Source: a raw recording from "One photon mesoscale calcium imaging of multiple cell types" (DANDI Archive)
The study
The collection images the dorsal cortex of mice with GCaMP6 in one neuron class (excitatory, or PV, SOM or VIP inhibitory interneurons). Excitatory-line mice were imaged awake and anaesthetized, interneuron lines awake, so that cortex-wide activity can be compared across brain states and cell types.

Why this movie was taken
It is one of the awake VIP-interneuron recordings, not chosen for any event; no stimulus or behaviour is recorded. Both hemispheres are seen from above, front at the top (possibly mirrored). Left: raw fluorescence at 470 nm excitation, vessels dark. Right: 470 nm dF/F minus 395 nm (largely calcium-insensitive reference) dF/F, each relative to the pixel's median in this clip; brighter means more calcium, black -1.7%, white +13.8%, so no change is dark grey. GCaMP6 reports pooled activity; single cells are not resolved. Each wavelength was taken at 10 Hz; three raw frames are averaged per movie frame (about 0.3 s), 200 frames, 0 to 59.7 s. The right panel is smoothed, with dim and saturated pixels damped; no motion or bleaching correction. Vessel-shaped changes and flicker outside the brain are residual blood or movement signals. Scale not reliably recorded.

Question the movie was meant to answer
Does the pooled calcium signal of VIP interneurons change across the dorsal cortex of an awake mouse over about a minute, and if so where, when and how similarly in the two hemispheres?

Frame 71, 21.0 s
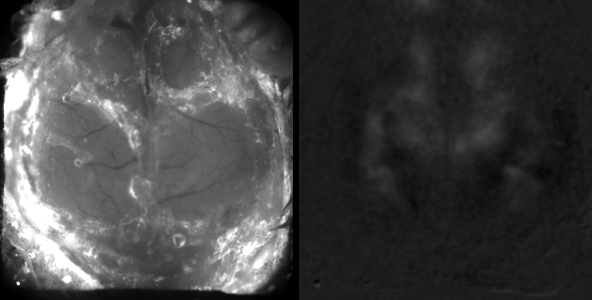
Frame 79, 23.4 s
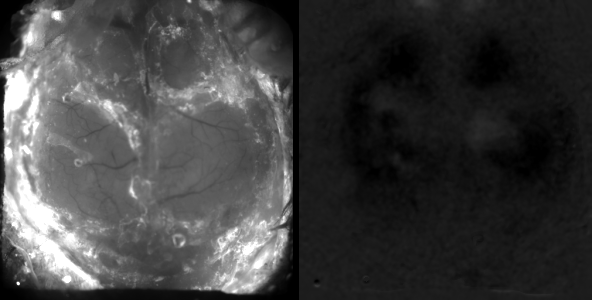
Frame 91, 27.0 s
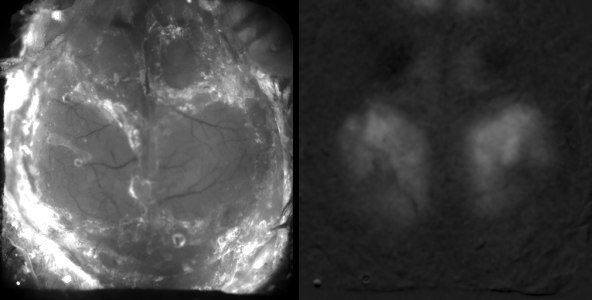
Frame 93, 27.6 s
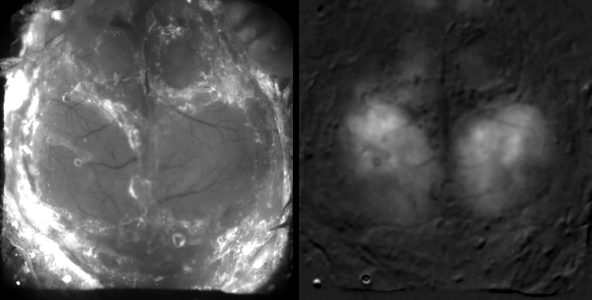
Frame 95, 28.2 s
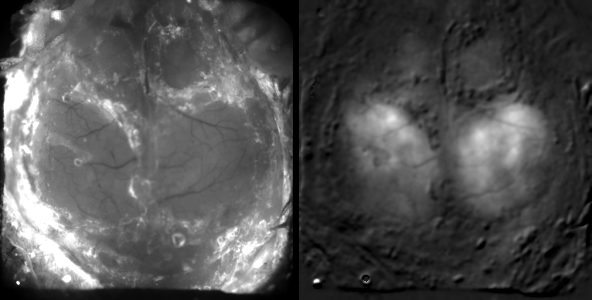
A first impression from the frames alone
A compact site switches on repeatedly through very different cortical states. Frames: a small bright focus appears in nearly the same neighbourhood at 16.8 to 18.6 s, faintly at 23.4 to 23.7 s, at 38.7 to 40.8 s, at 52.8 s and at 57.0 to 57.9 s, with frontal cortex high, low or falling. The notes link only the 52 to 58 s episodes. The opposite focus is obvious at 18.6, 52.8 and 57.9 s but weak or absent at the other times. Inference: a discrete body representation or densely labelled VIP cluster with its own input, for example from one small recurring movement. It lies close to a pial vessel and bright tissue, so a local optical origin must be excluded.

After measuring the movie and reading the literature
A shifting patch, not one fixed spot
Small bright spots of inhibitory-cell activity do appear repeatedly in one patch behind the frontal areas of this mouse's brain, but they land in different places within it and the patch is not clearly busier than its surroundings, so this looks like ordinary local map activity and not one special site.

The tests that would settle the cause could not be run: there is no limb video, tactile mapping, atlas registration, two-photon map or separate 395 nm movie. The recurrence test that could be run came out against a special site.

The foci themselves are seen in 5 of 5 listed episodes, and a few more. They are in raw 470 nm fluorescence with almost no inferred 395 nm counterpart, once a 3-px offset between panels, which I first missed, is corrected. The image is still at those times except during the bout at frames 92-104, which I drop. Frontal cortex was high, low or falling, as the reader said.

They are not one compact place. Outside the bout, centres span about 13 px each way, against fitting errors of 0.1-0.2 px and focus widths of 9-15 px. Nor are they demonstrably two places: the centres fit an even spread (p=0.57). The opposite focus moves as well. The patch is crowded if foci are scattered evenly over cortex, but not if regional density is kept (p=0.20).

What does hold is mirrored coupling of the inner part of the patch. In 3 of 4 medial foci the right mirror point was on at the peak, against 0 of 5 lateral foci. The two medial points correlate at 0.83 (0.79 in raw 470 nm) and no circular shift comes near this; it is 0.66 even without the three events. Lateral foci had a right lateral companion within 3 frames in 3 of 5 cases. The apparent 0.9-s delay is strongly shaped by the last event: the correlation falls from 0.64 to 0.35 without it. Sliding the left seed outward slides the best right partner outward.

Ordinary activity at varying points in a mirrored map, probably hindlimb, trunk or nearby parietal cortex, explains this best. The area and any movement trigger are inferred. Three-frame averaging, smoothing and the per-clip median cannot easily make moving, mirrored foci that are also in raw fluorescence; but smoothing blurs foci, averaging hides delays below 0.3 s, widefield pools depth and neuropil, and a one-minute excerpt gives few events. Chance recurrence remains possible.

In other movies, mirrored partner position appears in 4 of 5, not SOM15, and includes anaesthetised excitatory mice; the fine slope appears only here. Nothing here is shown to be specific to VIP cells.

The record says nothing about it and no source paper was found. The nearest work opened is PMC7026117, spontaneous bilateral limb and whisker motifs. What is left as new is only seeing such shifting mirrored foci in pooled VIP signal, in one mouse.

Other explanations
1. One discrete body site or dense VIP cluster with its own input (reader): about 7%. For: 5 of 5 listed episodes fall in one patch. Against: spread of centres, moving partner, hot spot not exceptional.
2. Chance recurrence of unrelated foci in an active region: about 15% as the full account. For: p=0.20, continuous centre spread. Against: medial pair coupling, kept in raw 470 nm.
3. Local optical origin: about 5% outside the bout. For: some foci lie only 3.5-6.6 px from a vessel (others 9.6-15.6 px); vessel/flank ratio follows the foci, r 0.53 (measured in left-panel coordinates). Against: aligned 395 contrast is near zero, no shift, the vessel brightens (spillover would do that), right partner in clean tissue. Frames 92-104 (surround +9.6%, moving image) may be shading and are dropped.
4. One site with its apparent centre pulled by background or bright tissue: about 10% (overlaps with 1). For: frame 80 centre depends on processing; static optical masking sits nearby. Against: fits include a sloping background, frames within an episode agree, right foci move too.

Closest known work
Nearest: PMC7026117 (opened). Spontaneous motifs matching forelimb, hindlimb and whisker templates, under anaesthesia and in quiet wakefulness, stated to be bilateral. Same: recurring spontaneous activity in limb cortex with a homologue. Differs: voltage dye, not VIP-specific, template based, no sub-area shift described in the passages read.
PMC5648115 (opened): homotopic GCaMP6 correlation, more focal awake. Differs: not VIP; seed maps, not single foci.
PMC10592480 (opened): bilaterally symmetric resting activity in Thy1-jRGECO1a mice. Differs: Not VIP; parcels.
PMC9683790 (opened): VIP cells in many dorsal areas incl. hindlimb/trunk S1 recruited by reward and punishment. Differs: task, two-photon, one or two areas per mouse.
PMC6814845 (opened): evoked hindlimb response with slightly delayed homotopic response; resembles the one delayed lateral event. Differs: evoked, voltage dye.
Left as new: only that such mirrored foci, shifting within one area, show in pooled VIP signal.

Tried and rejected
Subtraction artefact: rejected after alignment. Motion: rejected outside the bout. Uniform hot-spot test: superseded by p=0.20. Two discrete sites, my own earlier wording: withdrawn, gap p=0.57. Lateral site without partner, also my earlier wording: narrowed, lagged partner found. Misaligned raw-470 values of a check: replaced; a check had also given only 0.06% for frames 133-139 after baseline subtraction, where the baseline window held the preceding event. Lateral pair at zero lag: 0.51 and 0.47 against null 95th percentiles 0.60 and 0.49. Lateral pair in time segments: 0.24, 0.42, -0.58, 0.23. Fine mirrored slope as a general rule: not supported. Failed fits: right focus frames 5-8, right frames 131-133 and raw frame 80 not used. The fitted x in a check's summary fits was not printed; a check repeats them.

